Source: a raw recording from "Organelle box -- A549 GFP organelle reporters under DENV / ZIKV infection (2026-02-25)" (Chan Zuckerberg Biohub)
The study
Live A549 human lung adenocarcinoma cells, each well carrying one GFP-tagged organelle marker, were imaged in 3D on a spinning-disk confocal in two uninfected wells, a Dengue-virus well and a Zika-virus well. The collection allows organelles and cell shape to be compared with and without infection.

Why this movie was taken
It is one of 16 uninfected fields with this marker (wells A5 and B5), a baseline for the infected wells; it was not picked for any event. Left panel: GFP-tagged GOLGA2, a Golgi marker, as a maximum projection that may not span the whole cell depth, shown with gamma 0.7 and fixed contrast; the brightest parts can saturate. Only a minority of cells on this plate appear to carry the tag. Right panel: label-free phase of the same field, one plane. Four frames, at 0, 6, 12 and 18 h after the first frame; 0.352 µm per pixel. Cells can move, divide or detach unseen between frames. Bleaching, drift and focus are not corrected. Fields of one well may overlap.

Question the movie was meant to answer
Without virus, what do the Golgi signal, cell shape and cell number look like over 18 h, and do they change?

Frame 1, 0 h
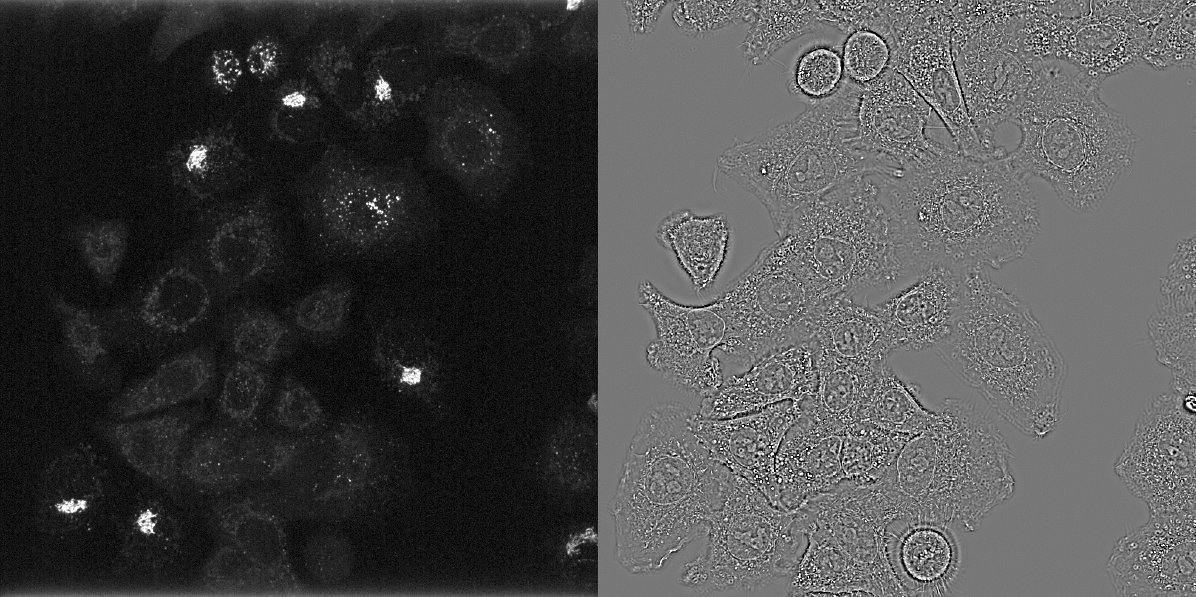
GOLGA2 (GM130) is a matrix protein on the cis face of the Golgi, where it helps capture vesicles arriving from the ER and helps link stacks into a ribbon. In other interphase mammalian cells, dynein draws that ribbon along microtubules to the centrosome beside the nucleus; at mitosis, CDK1 phosphorylates GM130 and the Golgi breaks up, so each daughter inherits fragments to rebuild from. Dengue and Zika replicate on ER membranes and mature through the Golgi, so this uninfected field shows how much Golgi and cell shape vary without virus.

The A549 cells form a spread, subconfluent sheet with free space at its margins. About six tagged cells well inside the field hold a compact, juxtanuclear Golgi, consistent with interphase. Two touching, rounded cells near the top instead carry GOLGA2 in scattered puncta; they are probably sisters finishing division, their Golgi not yet reassembled. A third round cell, at the bottom, has almost no tag and may be mitotic, though rounding alone cannot exclude detachment.

One broad, flat cell also has dispersed puncta, and a neighbour has a few, so Golgi scattering here requires neither rounding nor virus. The faint perinuclear haze in most other cells is probably autofluorescence or very low expression.

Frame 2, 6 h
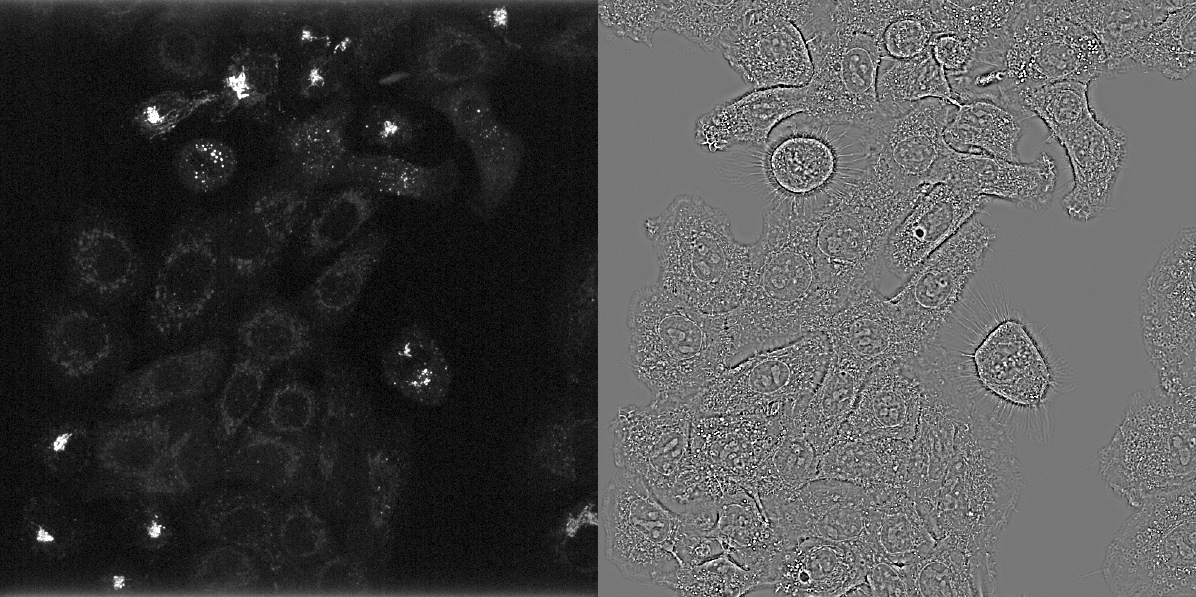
Cells are rounding, dividing and respreading in this uninfected sheet, and the Golgi is taken apart and rebuilt along with them. The isolated tagged cell at the right edge of the sheet, recognisable by its position, was flat with one compact Golgi; it has now pulled in, leaving radiating retraction fibres, and its GOLGA2 lies in two clusters plus puncta. It is probably entering mitosis, although one still frame cannot exclude respreading afterwards. At the opposite, left margin a fully round cell with similar fibres carries separate GOLGA2 spots, as expected if the ribbon has been dismantled for division. It sits where a flat cell with a compact Golgi lay at 0 h and may be that cell.

Other tagged cells look newly divided. At the lower-left margin two cells with compact Golgi have become four, each Golgi covering about half the earlier area, as if both had divided and shared out their Golgi, though one could have entered from outside. Near the top two small, round, touching cells, probably late sisters, already hold gathered GOLGA2 clusters, so the Golgi can regather before cells flatten.

The two rounded, punctate cells of 0 h are gone from their place. Two spread cells with bright compact Golgi now lie close by and may be those sisters, but six hours is too long to be sure. Fine GOLGA2-positive threads extend from one of them, possibly Golgi tubules.

Two adjoining spread cells hold dispersed puncta, so scattering persists outside rounding; they could be daughters of the earlier flat cell.

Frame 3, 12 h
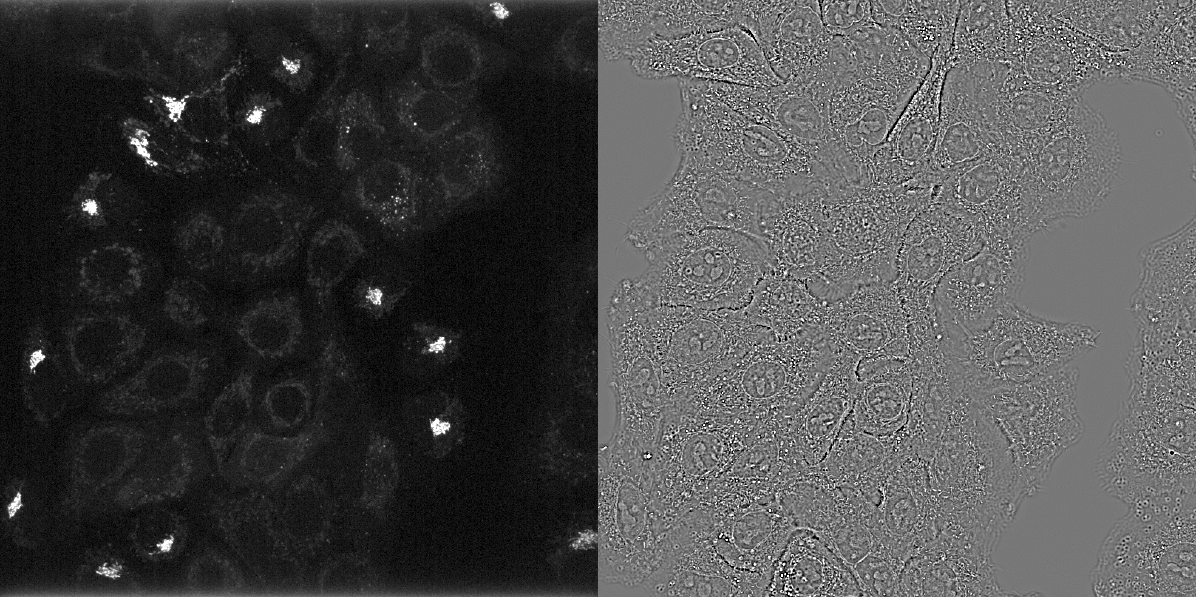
The cell that was pulling in at the right edge has probably divided, and its Golgi has been rebuilt. Two flat, adjoining cells now occupy its place, each with one compact GOLGA2 cluster beside its nucleus. This strengthens the mitotic reading at 6 h, though the division itself fell between frames and a third tagged cell nearby leaves the pairing unproven. In other cells, phosphatases reverse the mitotic phosphorylation of GM130 after anaphase, and dynein regathers the fragments, well within six hours.

The round cell with separate GOLGA2 spots is also gone; compact-Golgi cells lie nearby, but its daughters cannot be identified. The sheet has spread into much of its free space, probably through both division and migration.

Two or three dim cells still hold scattered puncta while spread, so theirs is probably not a mitotic state. Dispersed mini-stacks or tag in lysosomes could explain it. Threads still extend from the brightest Golgi.

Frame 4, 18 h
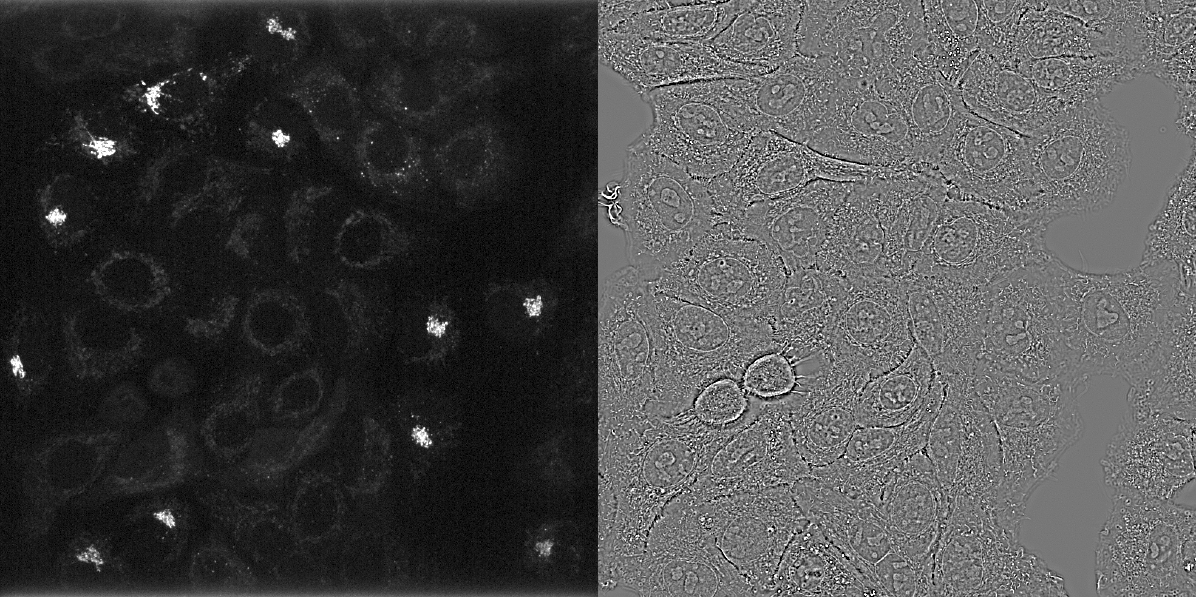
The sheet keeps dividing and closing its gaps, while most tagged cells keep an interphase Golgi. In the lower left of the sheet, two rounded cells with retraction fibres lie pressed together, most likely sisters in late division. They show only faint haze, so they say nothing about GOLGA2.

Cells now bridge the right-hand gap, including one with a compact Golgi. It is probably the tagged cell that had a protrusion pointing that way at 12 h, with the tagged cell behind it moving up; three compact Golgi remain in this group, so migration explains the change without division. Its Golgi lies on the far side of the nucleus, ahead of its probable path, as in many wound-edge cells.

One bright Golgi at the upper left has loosened into fragments along its nucleus, while its neighbour's is more compact; both cells remain spread. Dim puncta persist nearby. Without virus, then, compact Golgi predominate, but growth, crowding and some scattering belong to the baseline.

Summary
Golgi organisation in these uninfected A549 cells changes with cell rounding and probable division, but not only with them. In other interphase mammalian cells, GOLGA2 helps link Golgi stacks into a ribbon that dynein holds near the centrosome; mitotic phosphorylation helps dismantle it. At 0 h most brightly tagged cells held a compact juxtanuclear Golgi, while two touching round cells carried scattered puncta and were probably sisters finishing division. At 6 h a fully round cell held separate GOLGA2 spots, and the isolated tagged cell at the sheet's right edge had pulled in, its Golgi split into clusters. Elsewhere, two lower-left tagged cells had become four with smaller compact Golgi, and a small rounded pair already held gathered clusters. By 12 h flat cells with compact Golgi lay where the right-edge cell had been, so division and ribbon rebuilding are likely, though unseen. By 18 h the sheet had filled most of its free space, cells bridged the right-hand gap, and an almost untagged, late-dividing pair showed that proliferation continued. A few spread, dim cells held scattered puncta at every time point.

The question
The movie answers partly. The usual Golgi form does not change: compact juxtanuclear GOLGA2 predominates in bright cells in all four frames. Fragmented signal appears in rounded cells at 0 and 6 h, and dim scattered puncta in spread cells throughout. Cells cover about 71, 77, 86 and 93% of the field at 0, 6, 12 and 18 h, with transient rounding at 0, 6 and 18 h. Cell number rises, by eye from roughly 35 to roughly 50, although migration across the field edge contributes. Compact tagged Golgi, edge cells included, number about 8, 12, 14 and 12, so their rise came in the first 12 h. Six-hour gaps, few tagged cells, saturation and a single field prevent measuring division rates, Golgi dynamics or GOLGA2 amount.

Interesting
1. Spread, weakly tagged cells keep GOLGA2 in dispersed puncta. They could hold unlinked mini-stacks, or tag in lysosomes or aggregates. The dispersion is clear, its cause is not. Co-staining for giantin, TGN46 and LAMP1, with nocodazole-treated cells as a mini-stack reference, would separate these.

2. At 6 h the right-edge cell's Golgi was already in clusters while the cell was still angular. Ribbon unlinking may precede full rounding, as G2 severing does in other cells [PMC10941482]. Respreading after division is possible but less likely, because no sister lay beside it. My confidence is moderate to low. Imaging every few minutes with DNA and centrosome markers would order the events.

3. The tagged cell bridging the gap at 18 h has its Golgi on the far side of its nucleus, ahead of its probable path. This may reflect centrosome and Golgi polarisation that directs secretion forward. Such polarity may not need GOLGA2 itself: RPE-1 cells lacking it still oriented their centrosomes and closed wounds [PMC6464164]. Confidence is low, from one cell with an inferred track. Scratch wounds with frequent tracking, with and without Cdc42 or dynein inhibition, would test it.

